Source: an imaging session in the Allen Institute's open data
# A motor cortex that followed the spout more than it steered it

A mouse was asked to pull a water spout towards itself using 239 cells in its motor cortex. After a few easy opening trials, it succeeded on about one trial in five for some thirteen minutes. Later it succeeded 141 times in a row, and its successful trials took less than half as long. The curve looks like a circuit discovering the pattern of activity that the machine wanted.

The cells show no sign of that discovery. About half of them pushed the spout forward and half held it back, and the two halves changed in the same way. Performance rose first when the machine became more generous, and again when the whole patch of cortex slowly grew brighter. What the circuit did reliably, early and late, was something else: it burst higher and more often as the spout came near, and fell quiet when the approach ended, with or without water. All of this comes from one session in one animal.

## The circuit and the task

Layer 2/3 of motor cortex is a network of interconnected excitatory and inhibitory neurons. It receives input from sensory cortex and thalamus and passes its activity to the deeper neurons that command movement. In a brain-computer interface, the experimenter wires chosen cells directly to an outcome, so the activity that earns reward is exactly defined.

The usual version of this task uses one neuron. Daie and colleagues (2026, bioRxiv preprint) found that mice raise that neuron's activity within tens of trials while most of its neighbours change little. This session posed a different problem, because the spout was driven by the whole recorded population.

The mouse was a ten-month-old female whose excitatory neurons made the calcium indicator jGCaMP8s. The cells lay 125 micrometres deep in primary motor cortex, near the top of layer 2/3, and were imaged about 19 times a second. Each cell's signal includes light from the surrounding neuropil, the mesh of axons and dendrites between cell bodies. "The field" below means the average of the 237 cells with complete records.

Two rest periods, about six minutes in all, and a few short task runs came before 235 trials lasting 39 minutes. Each trial began with the spout withdrawn by 10 millimetres and a tone. Whenever a control signal computed from the cells exceeded a threshold, the spout stepped forward, faster for larger signals. Nineteen steps within ten seconds brought it into position, and a lick then released water. The first six trials, all rewarded and most apparently under a looser threshold, are set aside. "Early trials" are trials 7 to 100, and "best trials" are 131 to 215.

## 1. The cells pulled against each other, and noise took most of the steps

Each cell's influence can be recovered from the timing of the machine's commands. The control signal was a weighted sum in which about 120 cells counted positively and the rest negatively. The weights were the same in both halves of the session (correlation 0.95). On held-out data, this sum picked out the frames that triggered the machine with a score of 0.90, where 0.5 is chance. The field average and the best single cell reached only about 0.67.

The sum was poorly matched to what the circuit does naturally. The ten strongest patterns of resting activity held 27% of the variance among the cells but only 3% of the weighting, about the share expected for an arbitrary direction. When the cells rose together, their contributions mostly cancelled.

What remained was largely flicker. The control signal in one frame correlated at only 0.13 with the next, 52 milliseconds later. Calcium signals last much longer than that, so most of the fluctuation was probably noise in the measured light. Early in the task the signal sat one standard deviation below threshold and jumped across it in 17% of frames. Averaged over a quarter of a second, it would have produced only about one sixth as many steps.

The spout therefore crept forward whatever the mouse did. Replayed through the machine's later, more generous rule, activity from the second rest period moves it at 2.1 steps per second, as fast as activity from the early trials. The first, brighter rest period gives 3.4. The circuit could hasten the spout by shifting the average, but each single step said very little about which cells had fired.

## 2. The first improvement came from the machine

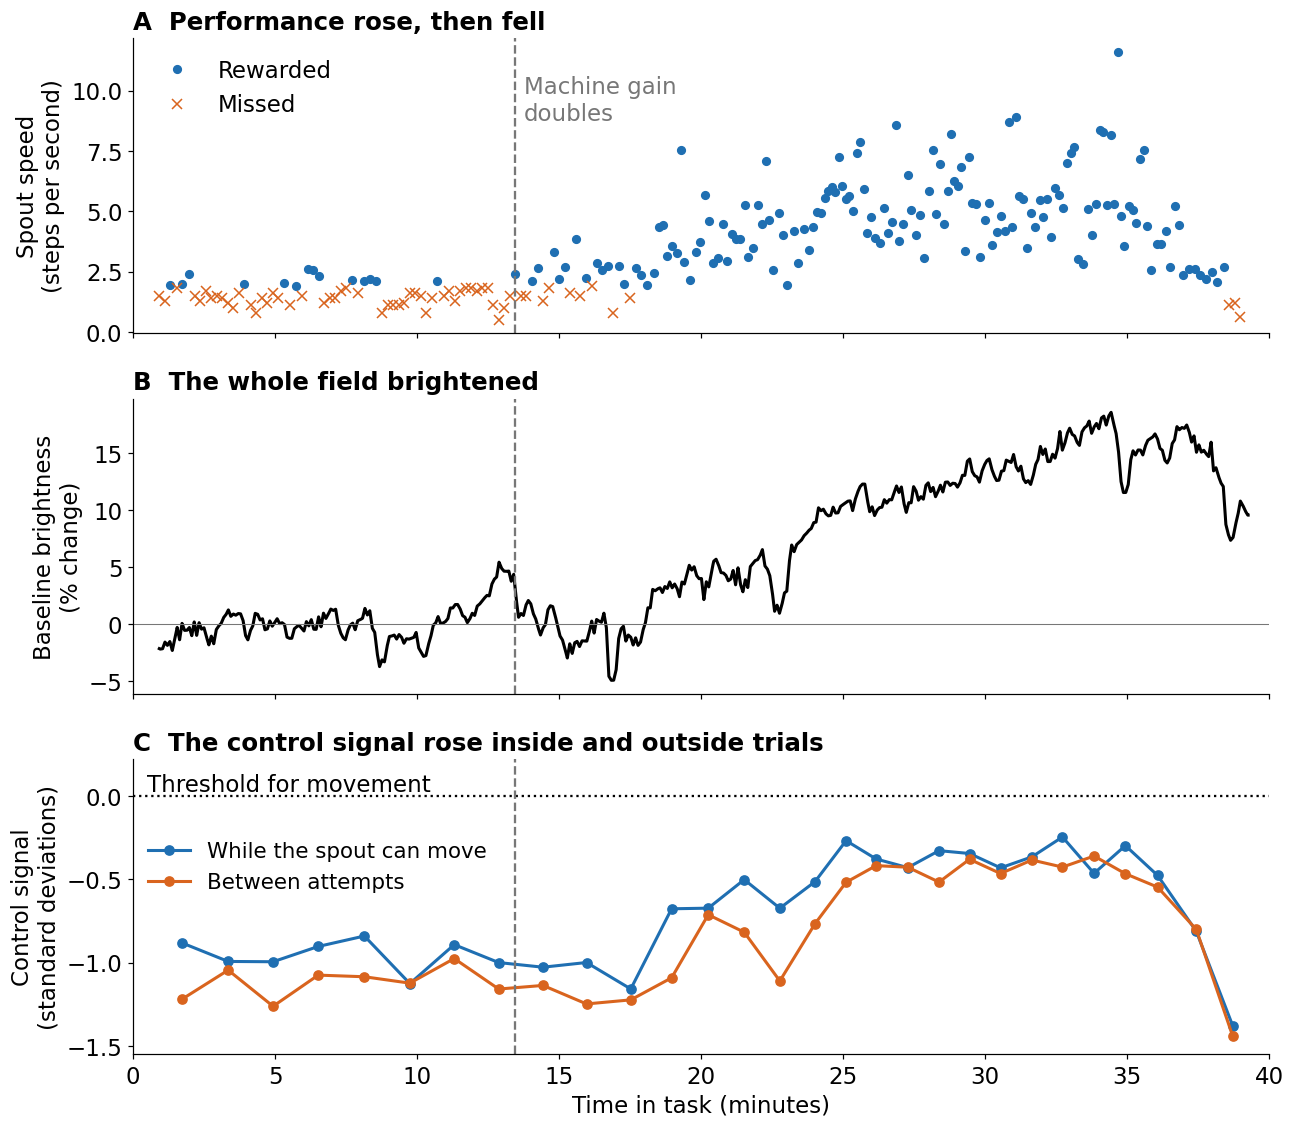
In trials 7 to 69 the mouse earned water 14 times out of 63, or 22%. In trials 70 to 100 it earned water 22 times out of 31, or 71%. The cells supplied no more drive. The control signal averaged 0.96 standard deviations below threshold in the first period and 1.00 below in the second.

What changed was the speed that a given signal bought. At about trial 70, the machine's gain roughly doubled. The shortest gap between steps in a typical trial fell from 0.20 to 0.06 seconds. No such adjustment is logged, but an abrupt change with constant neural input is most simply explained by the experimenter easing the task. The effect on success was large because the mouse had been falling just short, averaging 1.5 steps per second where 1.9 were needed.

## 3. The second improvement came with a brightening of every cell

From about the eighteenth minute, with the gain now steady, the control signal did rise. In the best trials the mouse succeeded 85 times out of 85, and the spout arrived in a median of 3.6 seconds, against 7.9 seconds in successful early trials.

This rise was not confined to the times when it was useful. The signal climbed by 0.61 standard deviations while the spout could move, and by 0.69 between attempts. Nor was it confined to the useful cells.

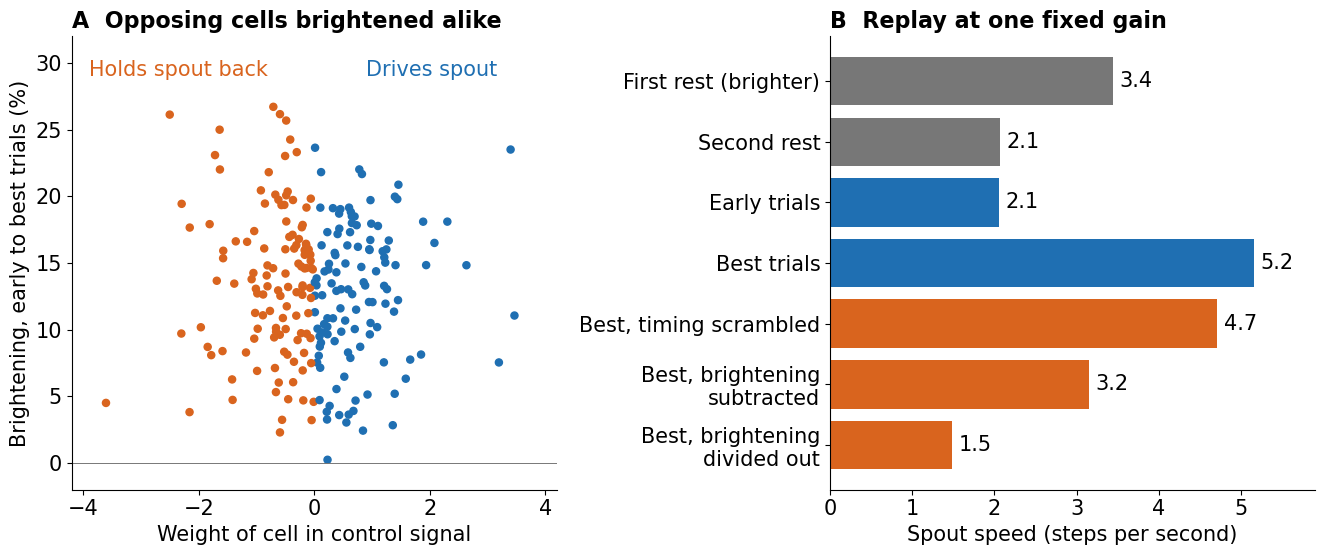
All 237 cells grew brighter, by a median of 13%. Cells that drove the spout brightened by 13.0%, and cells that held it back by 13.7%. A cell's weight did not predict its change (correlation −0.02). Dealing the same changes out to the cells at random did as well or better three times in four, although they were uneven enough to hide a modest selective change.

An indiscriminate rise helped because the two sides were not perfectly balanced: the positive cells together outweighed the negative ones by about 16%. At one fixed gain, activity from the best trials gives 5.2 steps per second, against 2.1 early on. Removing the shared brightening cuts this to 1.5 if it is treated as a scaling of all cells, or to 3.2 if it is treated as an equal addition to each. It thus accounts for between about two thirds and all of the improvement. Scrambling the timing of activity relative to the trials costs little, leaving 4.7.

The cause of the brightening is unresolved, and several facts point away from the cells' own firing. Cells that never showed a clear calcium transient brightened by 11%. The quiet moments after reward brightened as much as the peaks. The tissue also slid about 5 micrometres within the image over the same period, although its estimated depth barely changed. Even the two rest periods differed in brightness by 5%, with no task under way. From other work, changes in blood vessels alter the fluorescence of cortical neurons carrying a label that does not sense activity at all (Yogesh and colleagues, 2025, eLife).

A change in brain state remains possible. The brightening began as rewards became continuous. Among the clearly active cells, large transients also became more frequent, from 0.58 to 0.79 per minute, though mostly in cells tied to approach or drinking, which now had more occasions to fire. One guess is that steady drinking changed posture, blood flow or arousal, which brightened the field and so brought water faster still. The mouse may even have learned to hold such a state. That would be a very different solution from raising particular neurons.

## 4. The network burst higher and more often as the spout came closer

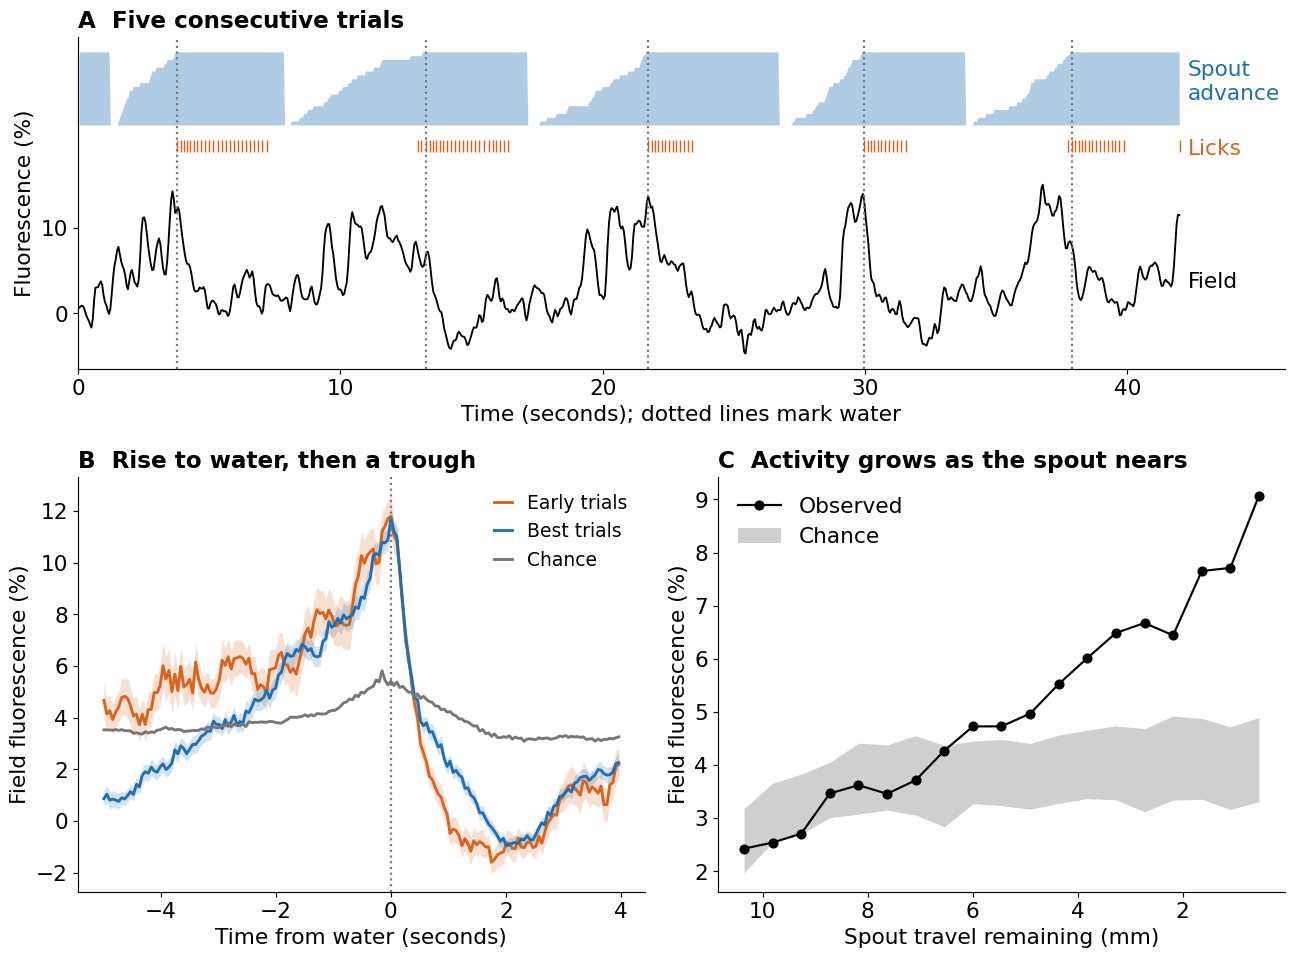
Within each trial the circuit had a clear pattern. The field stood about 2% above its running baseline with the spout fully withdrawn, 5% halfway, and 9% with one step to go. It peaked near 12% at the moment of water. Of the 237 cells, 206 were significantly brighter in the last second before water than in the first second of the trial.

The smooth average hides brief bursts on a rising background. Large bursts, reaching at least 9% above baseline, came about 6 times a minute in the first third of the spout's travel, 17 in the middle third and 25 in the last. Sharp rises of 5% or more, counted from any starting level, only doubled, from 15 to 31 a minute. The network followed distance somewhat more closely than time. In the best trials, spout position explained 28% of the field's moment-to-moment variance and time since the tone 18%. In early trials the shares were 11% and 6%.

Bursts nudge the spout, so some rise before reward is built into the task. But the same activity, replayed from arbitrary starting times, reaches only 5.3% in the half second before an imaginary reward, against the real 9.9%. The relation to position also held, at about half strength, on trials that failed. It held when the tongue had not yet touched the spout, and after allowing for the brain's shift of one to two micrometres during the approach.

The final peak did not grow with success. It measured 10.6% before early rewards and 10.1% in the best trials. The same cells carried it in both periods (correlation 0.92), and a cell's share was unrelated to its weight (0.01).

The likely source is the mouse noticing the spout and getting ready for it. In the published version of the task, a pole on the spout lets the whiskers sense its approach. Touch, expectation and movements, including unrecorded licks that fall short, could each excite motor cortex, and without video they cannot be separated here. Because a burst of 10% lifts the control signal by about half a standard deviation, a weak loop probably results: an approaching spout provokes bursts, and bursts bring it nearer. The timing of activity within trials added only about 9% to the spout's speed.

## 5. The field fell quiet when the approach ended, with or without water

The mouse licked within about 0.09 seconds of the spout's arrival and went on at about seven licks per second, typically for 1.7 seconds. Yet the field faded throughout this vigorous movement. It fell halfway from its peak in 0.4 seconds and reached a trough about 1% below baseline at 1.9 seconds, whether licking was brief or prolonged. It was lower after water than before on virtually all 165 rewarded trials examined, and 219 of the 237 cells shared the fall.

Drinking was not needed for the fall. When a failed trial ran out of time, the spout stopped where it was, typically three quarters of the way in. Within about a second, before the spout was withdrawn, the field dropped from 4.7% to 1.4% above baseline. It fell on 47 of 58 such trials. Two seconds after a large burst in mid-approach, the field still stood nearly 5% above baseline. After the 32 bursts that came as time ran out it was back at baseline, almost as low as after rewarded ones. The brain shifted by about 3 micrometres during drinking, but larger shifts did not bring clearly deeper troughs.

This patch of cortex thus seems more concerned with an advancing spout than with one that is merely near, or with drinking from it. A plausible mechanism is that the input driving the bursts ceases once the spout stops and the body settles. Local inhibition, or absorption of light by dilating vessels, could deepen the dip.

## 6. A few neurons divided the trial between them

The near unanimity of the cells is partly an effect of shared neuropil. The 48 cells that never produced a clear transient of their own still rose by 4.5% during the approach, compared with 6.4% in the clearly active cells. Much of the widespread signal therefore probably comes from axons and dendrites, including those of neurons elsewhere.

Large transients belonging to individual cells were scarce. By a strict criterion, only 45 cells, or 19%, produced at least ten that stood clear of the shared signal and of measured motion. They did so at a median of 0.6 per minute. These events probably reflect bursts of spikes, and weaker firing would have been missed.

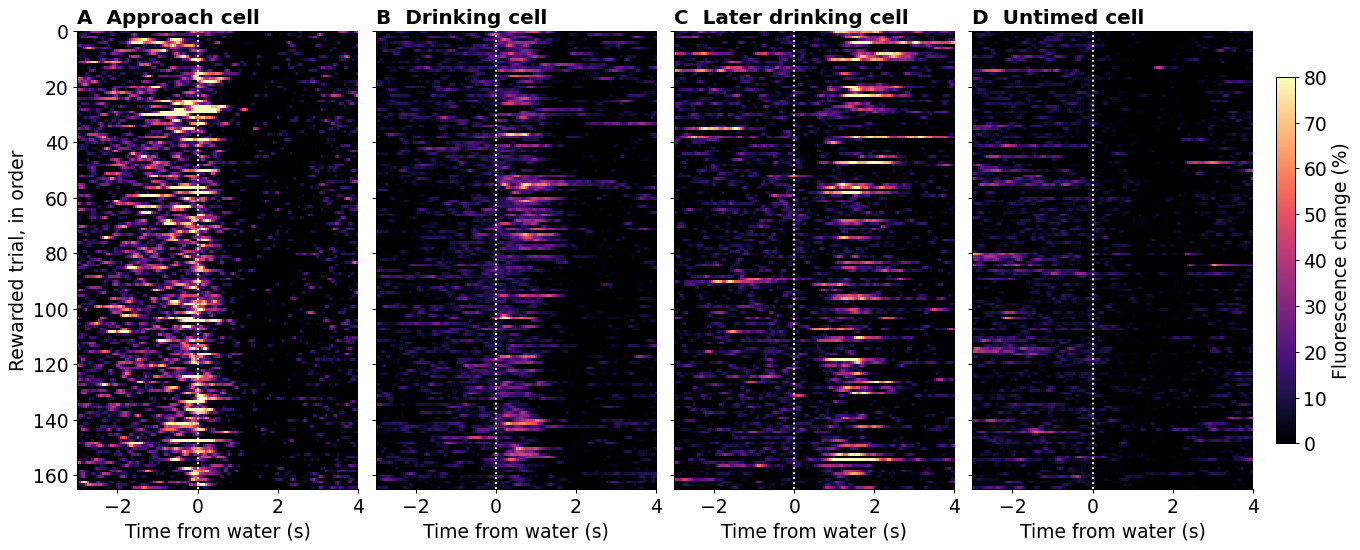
Nine of the 45 were approach cells. They placed 52% of their transients in the last third of the spout's travel or at its arrival, a period that took up 18% of the session. Eight of the nine peaked within about 0.15 seconds of water. Five others were drinking cells, which placed 58% of their transients in the roughly two seconds after water, a period that took up 16%. They rose as the surrounding field was fading, and at different delays: the two shown peaked at 0.7 and 1.5 seconds. The brain's shift during licking may add to the earlier peak. The remaining 31 cells showed no reliable preference for either period.

Both groups contained positively and negatively weighted cells, so their roles were not set by the interface. They probably reflect existing differences in input, with some neurons receiving signals about approach or preparation and others about the mouth or the water.

## 7. The network already burst at rest

With no task, large bursts came only 3 to 4 times a minute, against 10 to 11 during the task. But sharp rises from any starting level were about as common at rest, 16 a minute, as in the task, 16 to 20. The task gathered them into the approach, leaving only 8 a minute between attempts, and lifted their peaks. The approaching spout may thus have triggered a kind of collective event that the network already produced by itself.

Cells with frequent transients at rest tended to have them in the task (rank correlation 0.48). The 31 cells with no preferred moment were about equally active in both settings, at 0.5 and 0.6 transients per minute, whereas approach and drinking cells at least doubled their rates in the task.

Cells that followed the field closely at rest tended to rise most as the spout approached (0.44). With the shared signal removed, the pattern of correlations among active cells at rest resembled that in early trials (0.71), and changed little between early and best trials (0.86). However, cells with no clear transients showed the same stability (0.74 and 0.89). It may therefore belong to the neuropil or to common motion, and does not show that connections among these neurons stayed fixed.

## 8. Success faded as the image drifted

In the last 20 trials the spout slowed to half its best speed, and the final three trials failed. By the last six, the control signal had dropped 0.9 standard deviations from the best trials, to below its starting level. General dimming explains only a quarter of that drop. The rest came from uneven changes: 23 cells lost more than 15% of their brightness while 95 gained.

This uneven pattern grew smoothly over more than ten minutes, alongside a sideways creep of the image of about 2 micrometres. The earlier slide also reversed by nearly 3 micrometres. Cells slipping relative to their outlines or to the plane of focus are the probable cause. Waning thirst may have contributed, since licks per reward fell from 14 to 10, but the mouse still met the spout within 0.11 seconds.

## What this says about the circuit

Other work shows that motor cortex largely keeps its existing patterns of joint activity during learning that takes less than an hour, and that it can still raise a single rewarded neuron within minutes. Here it faced an arbitrary balance among 239 cells, with feedback dominated by noise, and no selective change was detectable in 39 minutes. A reasonable guess is that the steps were too weakly tied to any cell's firing for reward to strengthen the right connections. One session cannot show that the problem is unlearnable. It does show a superficial motor network that rose to the same peak before its scarce early rewards as when the mouse could hardly miss, and that subsided when the spout stopped coming.

